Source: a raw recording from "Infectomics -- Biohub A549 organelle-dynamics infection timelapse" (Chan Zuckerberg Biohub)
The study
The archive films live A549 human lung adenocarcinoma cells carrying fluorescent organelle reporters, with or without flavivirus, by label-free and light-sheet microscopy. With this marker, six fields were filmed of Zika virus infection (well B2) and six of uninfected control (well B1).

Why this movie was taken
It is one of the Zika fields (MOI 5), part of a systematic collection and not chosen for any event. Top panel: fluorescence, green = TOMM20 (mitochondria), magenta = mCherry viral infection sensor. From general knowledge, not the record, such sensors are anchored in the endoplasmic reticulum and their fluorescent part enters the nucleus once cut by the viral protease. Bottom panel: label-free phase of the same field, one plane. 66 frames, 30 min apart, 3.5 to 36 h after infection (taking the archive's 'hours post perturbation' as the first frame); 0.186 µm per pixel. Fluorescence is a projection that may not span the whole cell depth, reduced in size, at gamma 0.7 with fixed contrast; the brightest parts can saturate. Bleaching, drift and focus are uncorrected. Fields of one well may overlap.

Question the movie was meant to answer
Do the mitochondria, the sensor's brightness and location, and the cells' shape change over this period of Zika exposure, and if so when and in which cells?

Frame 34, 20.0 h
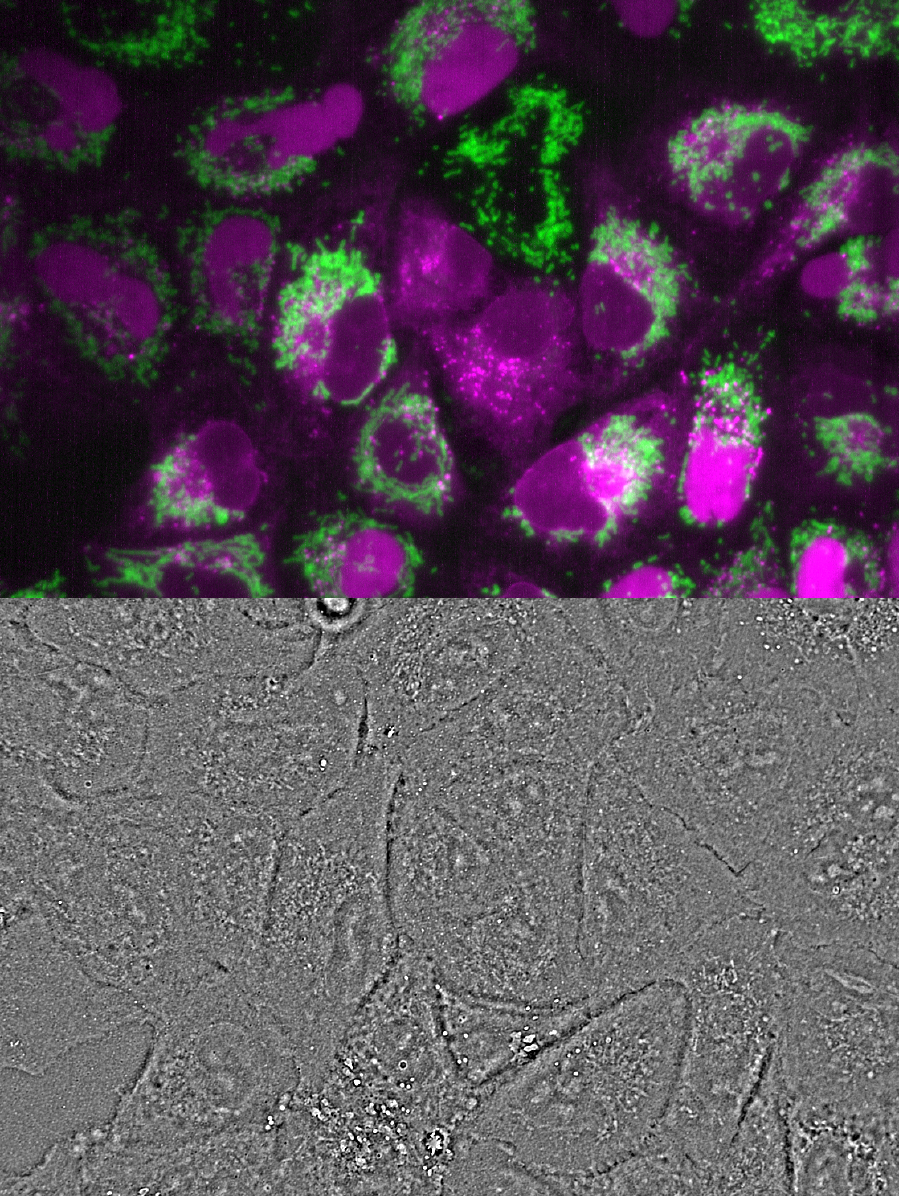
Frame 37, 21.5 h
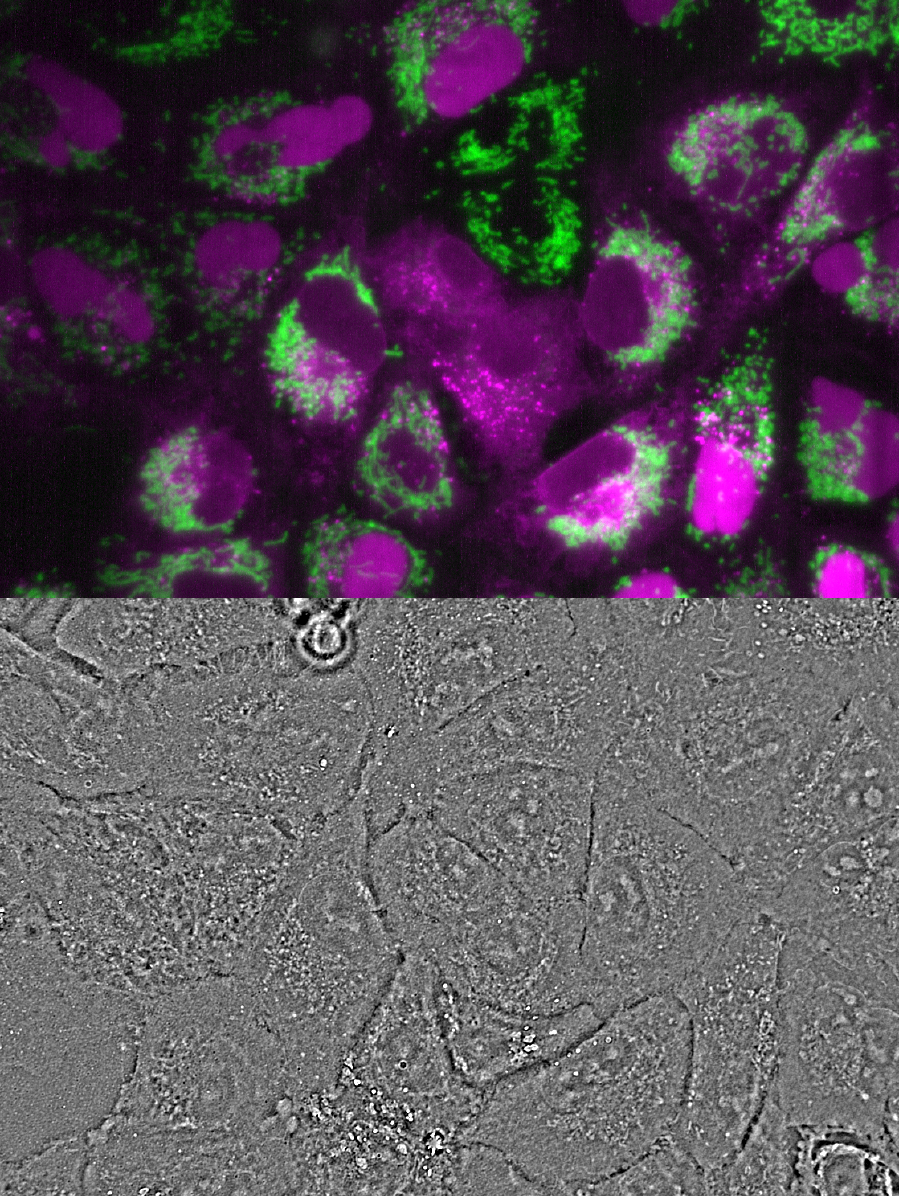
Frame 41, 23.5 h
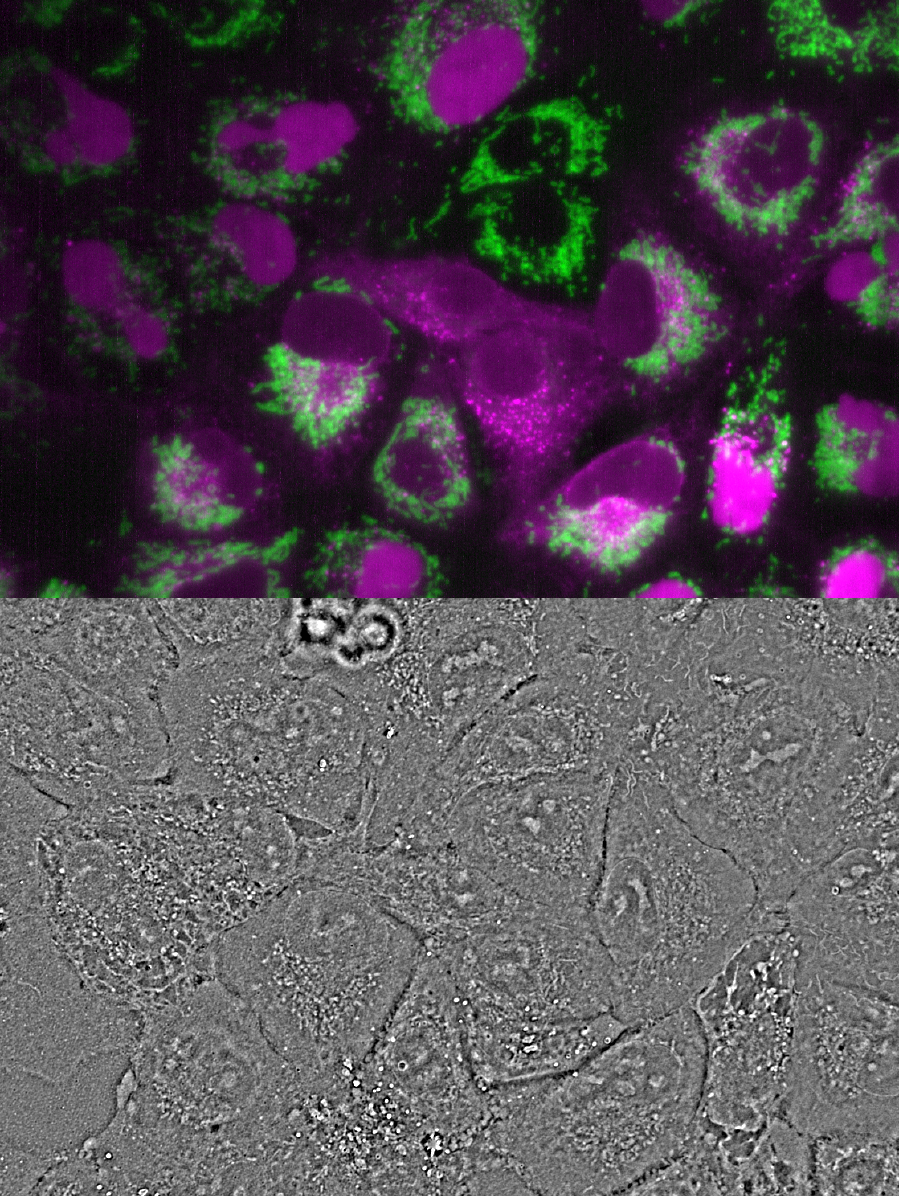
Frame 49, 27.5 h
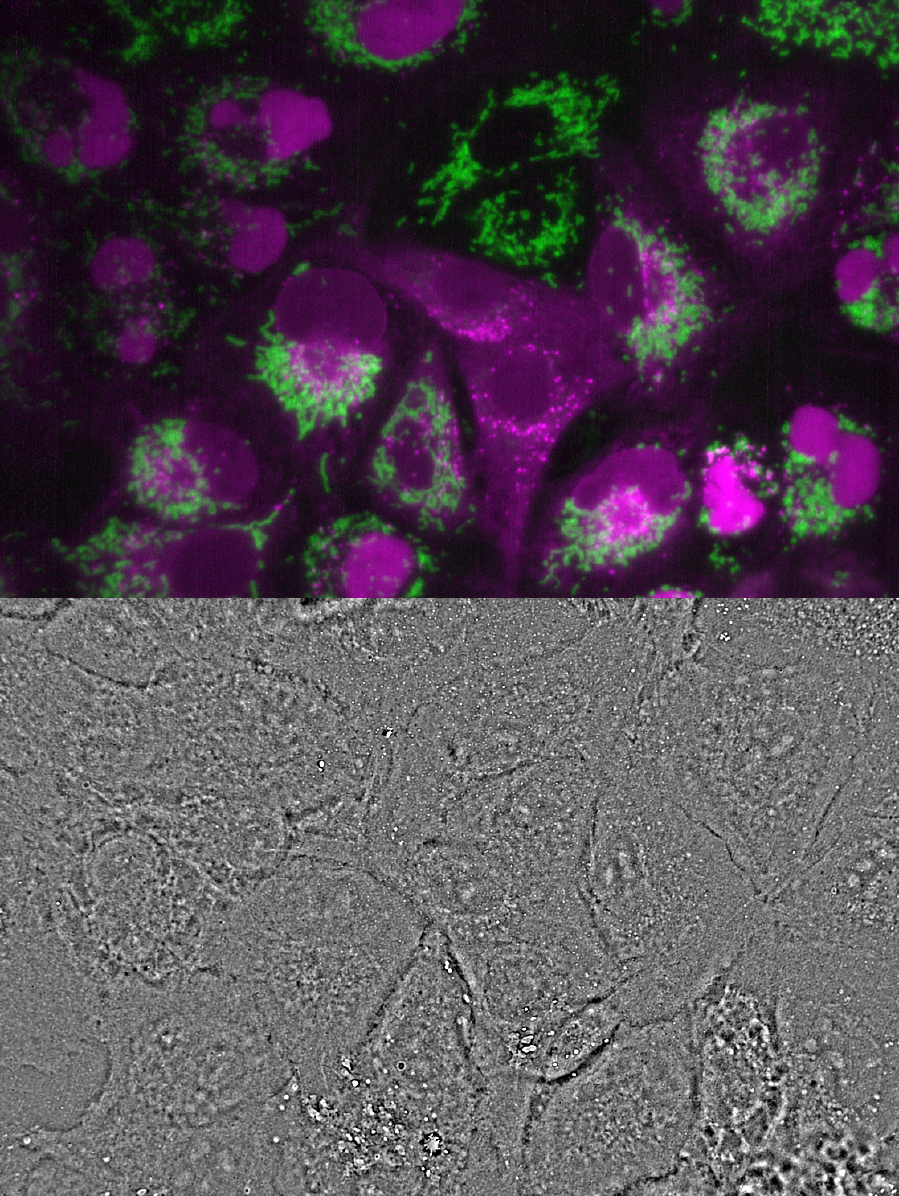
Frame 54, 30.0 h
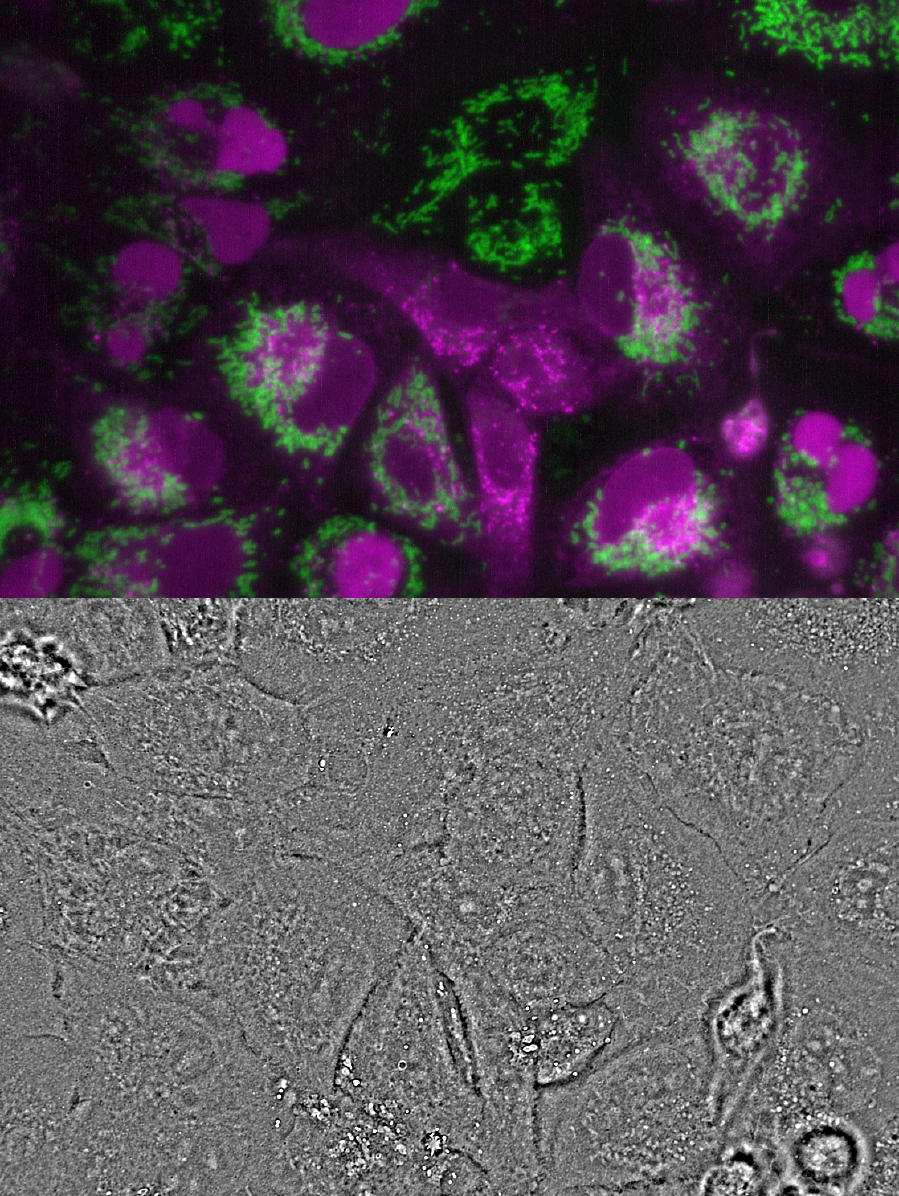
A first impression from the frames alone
Interphase nuclei pinch into lobes or separate bodies in sensor-activated cells. Seen: an oval nucleus in the spread left daughter becomes a dumbbell at 20 h and two unequal bodies by 25-26 h; the upper-left nucleus bulges from 18 h and becomes irregularly lobed; the right-edge nucleus shows two lobes from 21 h to the end. None of these cells rounds. Dim-nucleus neighbours are at most kidney-shaped. Inference: a growing perinuclear compartment, perhaps viral ER, or cytoskeletal tension could constrict the nucleus; a lamina weakened by infection is another possibility.

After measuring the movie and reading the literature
One Zika-exposed cell's nucleus pinches into two lobes
In one Zika-exposed lung cell with its infection sensor on, a single nucleus was drawn out into two lobes without cell division, but uninfected cells also had lobed nuclei and one of them pinched and relaxed, so infection is not shown to be the cause.

What could not be tested comes first. Whether infection causes pinching needs rates of oval-to-lobed change in infected and control nuclei. Two segmentations failed on dim nuclei, so no rates exist here, and nothing marks lamina, DNA, viral compartment or microtubules.

What is seen. Of three named cells, one fits. The left daughter, born at about 14-15 h, has one oval nucleus by 17.5 h. It bends, narrows and becomes two unequal lobes by about 27 h. Solidity falls, unevenly, from about 0.93 to 0.70-0.75. The neck dims from 77 to about 40 grey levels against background near 20, so a residual link, or out-of-plane nucleus, remains likely. Summed signal dips by about 30% at frames 47-50 and returns, so it is only roughly kept. Continuous tracking makes overlap of two cells unlikely. The cytoplasm becomes granular or vacuolated and the cell dies at frames 57-58, so approaching death is a confounder.

The right-edge nucleus becomes bilobed from 26 h and stays so, but it is cut by the frame and its early mask includes the puncta zone. The upper-left nucleus fails on timing: it and its neighbour are multilobed at 7 h, while the sensor is dim.

Other movies. One of two other Zika fields has a clear related cell, a recently divided nucleus bent into a banana and dumbbell; the other shows mild bending. Many activated nuclei stay oval, so activation is not sufficient. All three control fields contain lobed or bilobed nuclei. One control nucleus looks oval at frame 30, constricted at 32-38 and oval again by 42-48, by real change or by rotation in the projection. An uninfected daughter has two nuclear bodies after mitosis.

Explanation. I favour ordinary A549 nuclear lobulation, with one extreme case in an activated, recently divided, soon-to-die cell. A juxtanuclear compartment may shape the indentation, and Zika replication vesicles gather on one side of the A549 nucleus. Against that, clefts also face away from the cluster in the right-edge cell and in a control, and I did not measure direction.

Source and literature. The record has no paper. The nearest opened paper, PMC13288479, describes the one-sided vesicles but returned no passage on nuclear shape. What is left is one live sequence and a testable lead: score transitions per tracked nucleus with a DNA or lamin marker, blind to infection.

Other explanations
(1) A juxtanuclear compartment (organelles, with or without viral ER) indents the nucleus: about 40%. FOR: the main concavity lies beside puncta and mitochondria in the left daughter's sister, right-edge and B_2_000000 cells; Zika vesicles gather on one side of the A549 nucleus at the MTOC. AGAINST, by eye: the right-edge nucleus also has a notch facing away (frames 49-54), the upper-left cell has puncta on both sides, and a control nucleus is cleft on the side opposite its cluster. Concavity direction was not measured. (2) Post-mitotic nuclear shape error: about 25% as contributor. FOR: left daughter and B_2_000000 cell had recently divided; an uninfected daughter shows two bodies after mitosis (other8, frames 45-62). AGAINST: left daughter first had one oval nucleus. (3) Pre-death change: about 30% for the left daughter. FOR: vacuolation, then death. AGAINST: upper-left and right-edge cells stay lobed to frame 66 without obvious death. (4) Overlap or binucleate cell: under 5% for the left daughter, given continuous tracking and a thinning bridge; not excluded for the right-edge cell. (5) Infection-weakened lamina: no test here; about 10%.

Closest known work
Nearest opened: PMC13288479 (by keyword): WNV and ZIKV replication vesicles cluster on one side of the nucleus at the MTOC in A549, with a vimentin cage-like structure. Same cell line and time window; shape keywords (kidney, indent, deform, lobed, distort, nuclear shape) found nothing; images not seen. What is left as new is one live oval-to-dumbbell sequence in a sensor-activated cell, not shown to be infection-caused. Other papers opened by keyword, no nuclear-pinching passage returned: PMC10754076 (live ZIKV ER clusters converge near the nucleus), PMC13517270 (NS3-driven compartment), PMC5915449 (Zika factory by EM), PMC9640912 (live dengue protease reporter). Abstract only, not opened: PMC13761373, nuclear blebs typically form within 12 h of mitosis; PMC12863304, paclitaxel interphase nuclear aberrations; PMC8019731, microtubules/dynein in neutrophil hypersegmentation with H. pylori; PMC7354628, DENV/ZIKV protease and nucleoporins.

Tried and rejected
Key test failed: seeded watershed leaked or under-filled dim nuclei; a multi-threshold detector accepted bright perinuclear patches and returned objects in controls. Neither is used for rates. Complete splitting rejected: bridge above background. My first version said that pinching of an oval nucleus was not seen in controls, that two of two other fields repeated, and that lobing followed activation in three cells; the first is contradicted by a check, the second is narrowed to 1 of 2, and activation time was not measured per cell, so the third is withdrawn. Projection: the movie is a projection that may not span the whole depth, so nuclear rotation, or a neck leaving the imaged depth, could make apparent constriction or separation; it may explain the control nucleus that constricts and relaxes, and the left daughter's dimmer neck and signal drop at frames 47-50. Gamma and fixed contrast do not create two lobes. Left-daughter median grey is 57-88, so it is not saturated. Bleaching or whole-field drift would not reshape one nucleus. Still-frame excerpting is not the cause: every frame from 29 to 58 was measured.

